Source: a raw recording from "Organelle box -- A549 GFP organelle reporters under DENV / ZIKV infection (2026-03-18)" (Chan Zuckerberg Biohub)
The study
Live human lung adenocarcinoma A549 cells, each well carrying one GFP-tagged organelle marker, are imaged in 3D every 6 h on a spinning-disk confocal in dengue-infected, Zika-infected and two uninfected control wells.

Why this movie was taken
It is one of 8 dengue fields (well C2) in a systematic collection comparing organelles across conditions; it was not chosen for any event. Left panel: GFP-TOMM70, marking the mitochondrial outer membrane, as a maximum projection that may not span the full cell depth, gamma 0.7, fixed contrast, brightest parts may saturate. Right panel: label-free phase of the same field, one plane, reconstructed from brightfield. No channel reports which cells are infected. There are 4 frames, at 0, 6, 12 and 18 h after the first; filming began a few hours after virus addition, dose not given. Scale 0.353 µm per pixel; GFP is shown reduced in size. Cells can move, divide or detach unseen between frames. Bleaching, drift and focus are uncorrected. Fields of one well may overlap and are not independent replicates.

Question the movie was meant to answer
Do the mitochondrial marker's distribution, shape or brightness, or the cells' number and form, change over 18 h in a dengue-exposed well, and if so, how?

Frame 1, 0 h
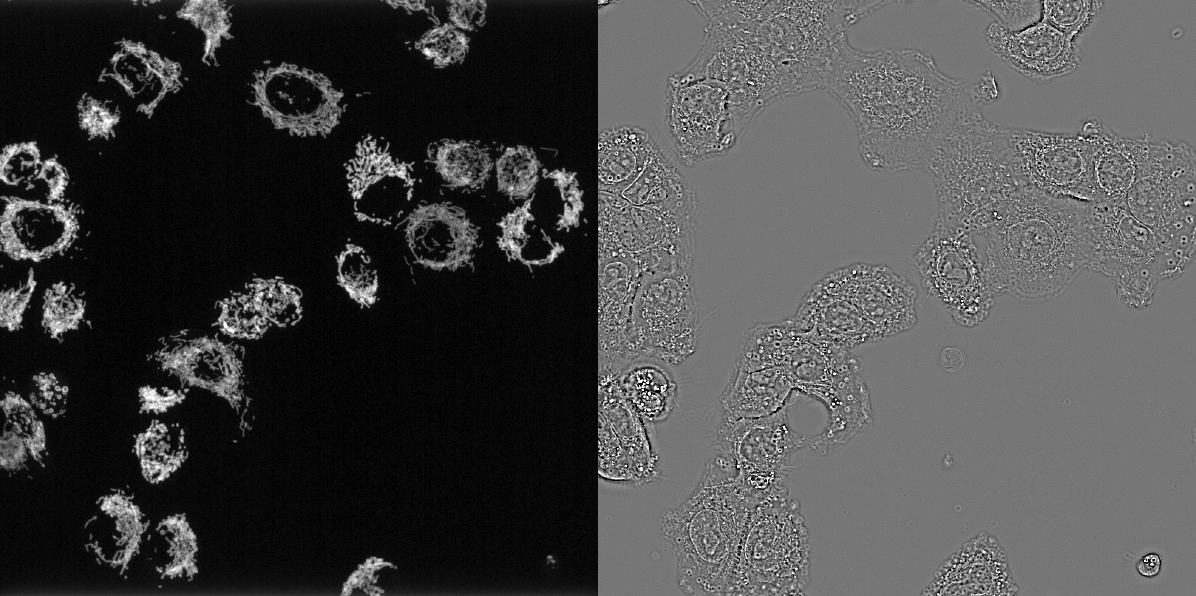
These A549 lung epithelial cells carry GFP on TOMM70, an outer-membrane receptor that takes chaperone-delivered precursor proteins into mitochondria and, in other work, helps relay MAVS antiviral signalling. Mitochondria normally fuse, divide and travel along microtubules, so their shape reports the balance of these processes and cell stress. Dengue replicates on ER membranes that contact mitochondria; other studies report both elongation, through reduced DRP1 activity, and fragmentation, through mitofusin cleavage. The movie asks whether either appears as infection has time to progress.

At this first time point most cells look healthy: they spread in cohesive islands with thin free margins, and their mitochondria crowd around dark nuclei, leaving the outer cytoplasm nearly empty. Network form already differs between neighbours. In the close-up, one cell extends long, fine tubules into a tapering process, while the cell at the bottom holds mostly short rods and dots. One rounded, granular cell at the edge of the left-hand island has separate, swollen mitochondria, seen as hollow rings because TOMM70 lies on their surface. That cell is probably stressed or dying, but nothing here shows whether it is infected. So early after virus addition, this variety is the baseline, and may be ordinary cell-to-cell variation.

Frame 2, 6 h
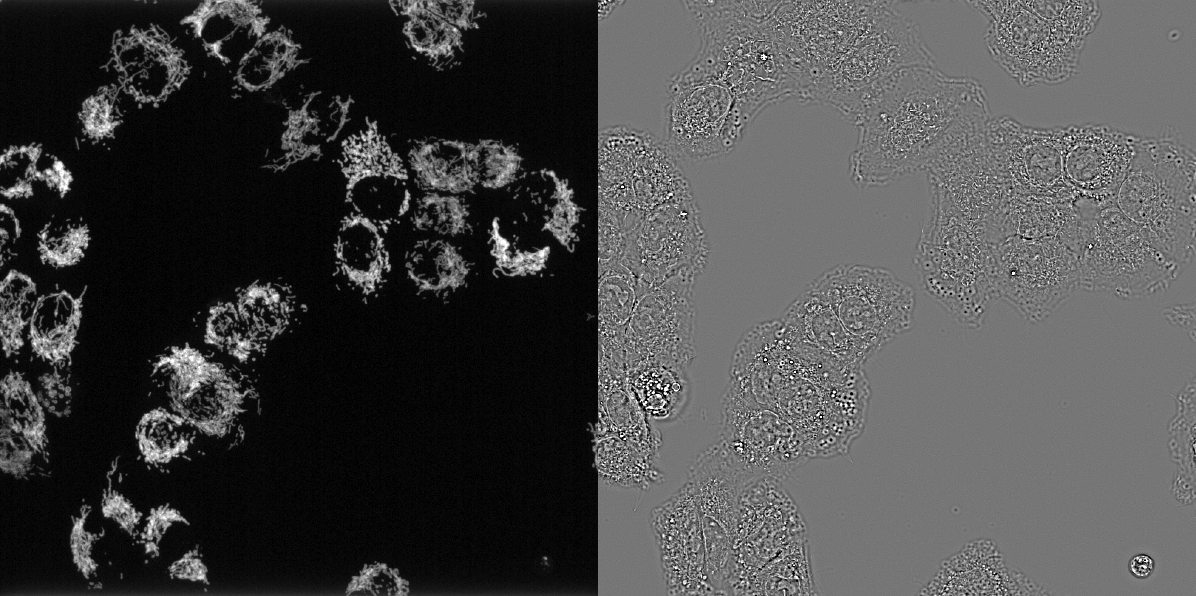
The cells are still growing and rearranging, and their mitochondria show no common shift toward fragments or long tubules. In the right-hand island, one broad cell with a wide mitochondrial ring is replaced by two smaller cells, each with its own network and about half the TOMM70 signal, most simply explained by an unseen division. In the left-hand island, a large ring likewise gives way to a smaller crescent and a second network cut by the field edge, probably another division. The lowest group also gains separate mitochondrial clusters and probably a cell.

In the central island the cells close the gap between them. The cell with the tapering process does not simply pull its mitochondria back: its nucleus and dense network move about 10 µm into the region beneath the process, while a few loose tubules stay as far out as before. Its lower neighbour keeps short rods and dots. In the right-hand island, one cell packs mitochondria into a dense, bright band beside the nucleus, as crowding alone could produce.

The rounded, granular cell still contains hollow, swollen mitochondria, now fainter: it has neither recovered nor detached, so this is a lasting state. It remains an exception, and nothing yet separates a dengue effect from ordinary variation.

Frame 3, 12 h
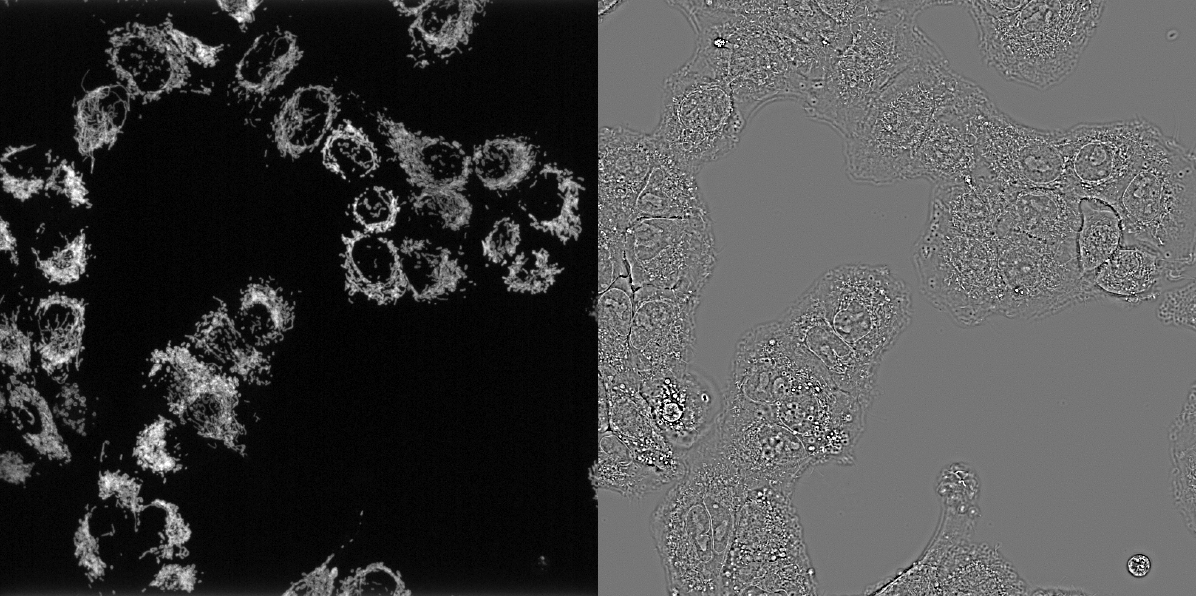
The cells keep multiplying and most still look healthy, while mitochondria in part of the central island pack together. Its lowest cell trades a ring around the nucleus for a dense crescent of stubby rods and beads. The crescent covers about a fifth less area with unchanged total TOMM70 signal, and this cell already held rods and dots, so gathering explains it better than new fission. A neighbour looks more beaded, through stress, infection or the cell cycle; beside it, large granules crowd around a nucleus, perhaps vacuoles or lipid droplets. Other cells, including one in the left-hand island, keep long tubules, so the change is local.

In the right-hand island, two small, sharply bordered cells, each with its own network, replace the cell with the dense mitochondrial band. They are probably daughters still spreading after an unseen division, so that band need not have signalled damage. Next to them, a cell with coarse, bright mitochondria gives way to two small rings that together hold about the same signal, probably another division.

The granular cell keeps faint, hollow mitochondria, now more scattered, yet it has a broader thin margin, so it remains attached. At the bottom edge, a cell body leads into a stalk with a granular knob almost free of TOMM70 signal: a protrusion or perhaps a retracting, stressed cell.

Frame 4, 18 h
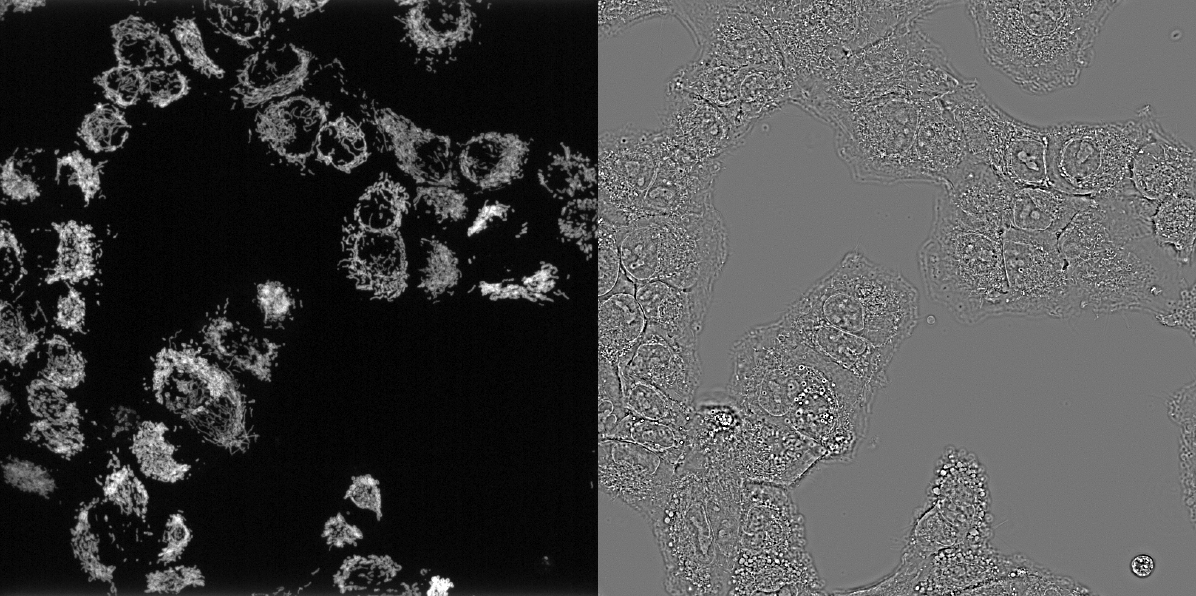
The cells keep dividing and holding together, and their mitochondria still diverge locally rather than shifting as a population. In the left-hand island, an elongated cell and a ring-shaped network each give way to two smaller nuclei with their own networks. At the outer edge of the right-hand island, two small, sharply bordered cells with short, dim mitochondria replace the cell that held a long mitochondrial arc. Three small rings also lie close together at the upper left. All are most simply explained by unseen divisions.

In the central island, the end cell stays broadly spread but gathers its crescent into a compact cluster beside the nucleus without gaining total TOMM70 signal, perhaps through more inward transport along microtubules. Of its larger neighbours, one has coarse beads around its nucleus; in the other, long parallel tubules lie beside the persistent large granules. The lowest cell keeps its crescent of stubby rods.

The probable daughters from 12 h have flattened, and bright clumps in their place hold about the same total signal, so mitochondria have gathered rather than multiplied.

The granular cell shrinks into the junction where the left and central islands meet, its hollow mitochondria fainter still. The bottom-edge stalk is now a broad, granular projection with mitochondria-filled cells, favouring advance over retraction; a cell with much brighter TOMM70 appears beside its base. None of this can be assigned to dengue without an infection marker.

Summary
Mitochondria continually fuse, divide and travel along microtubules, so their form reflects this balance, cell shape and stress. TOMM70 on the outer membrane lets us follow that form. At 0 h neighbours already differ: some hold long tubules, others rods and dots, and one rounded, granular cell holds hollow, swollen mitochondria. By 6 h cells have closed the gap in the central island, and one cell's body has moved into the region beneath its process. New pairs at 6, 12 and 18 h, often sharing about the TOMM70 signal of the cell they replace, suggest repeated unseen divisions. Mitochondrial groups rise from about 30 to more than 40 by eye, partly through cells entering the field, and cell cover grows from about 47% to 62%. At 12 h one central-island cell packs its rods into a crescent, while other cells keep tubules. By 18 h the end cell has a compact perinuclear cluster, bright clumps appear in the right-hand island, and the left and central islands have met. The granular cell persists while its signal fades.

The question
The movie answers partly. Cell number increases across 0–18 h, cells stay cohesive, and no widespread rounding or loss appears. Mitochondria change locally: packed rods and beads in the central island (12 and 18 h), compact or bright clumps (18 h), and fading swollen mitochondria in one cell (0–18 h). I see no population-wide fragmentation or elongation, and median TOMM70 brightness falls only about 10%, as in three uninfected fields, so bleaching or focus may suffice. Those fields also spread by a similar factor, and they too contain dense clumps, crescents, unusually bright cells and granule-rich cells; these forms are therefore not specific to dengue. A few fields cannot exclude a subtle effect. The movie cannot say whether dengue causes any of this: infected cells are unmarked and early stages may dominate; in A549 cells given a high dose, impaired mitochondrial fusion was reported at 24 h (PMC4696832).

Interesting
1. The probable daughters in the right-hand island have small, open networks at 12 h, but bright clumps with about the same total signal occupy that region at 18 h as the area flattens. This favours inward gathering over new TOMM70, and similar clumps occur in uninfected cells. The clumping is clear; cell identity and borders are less certain. Imaging every 10 minutes with membrane and microtubule labels would test it.

2. The granular cell keeps hollow mitochondria for 18 h without detaching, suggesting slow decline rather than rapid lysis. Its mean signal falls by almost half, more than the field as a whole, though at 18 h it may lie partly out of focus. Persistence is fairly certain, its cause unknown. A membrane-potential dye, a caspase reporter and later viral-antigen staining would separate depolarisation, apoptosis and infection.

3. Large granules lie in a central-island cell from 0 h, gather at its free margin by 6 h and crowd around its nucleus by 12 h. At 18 h they accompany long tubules, while the adjacent nucleus is ringed by coarse beads. The bottom-edge cell is also granular from the start. They could be lipid droplets, on which dengue capsid protein is known to accumulate (PMC2760139), or vacuoles. Their early presence, and similar granules in control wells, weaken an infection reading. Lipid-droplet and lysosome dyes, with NS3 staining in infected and control wells, would test this.

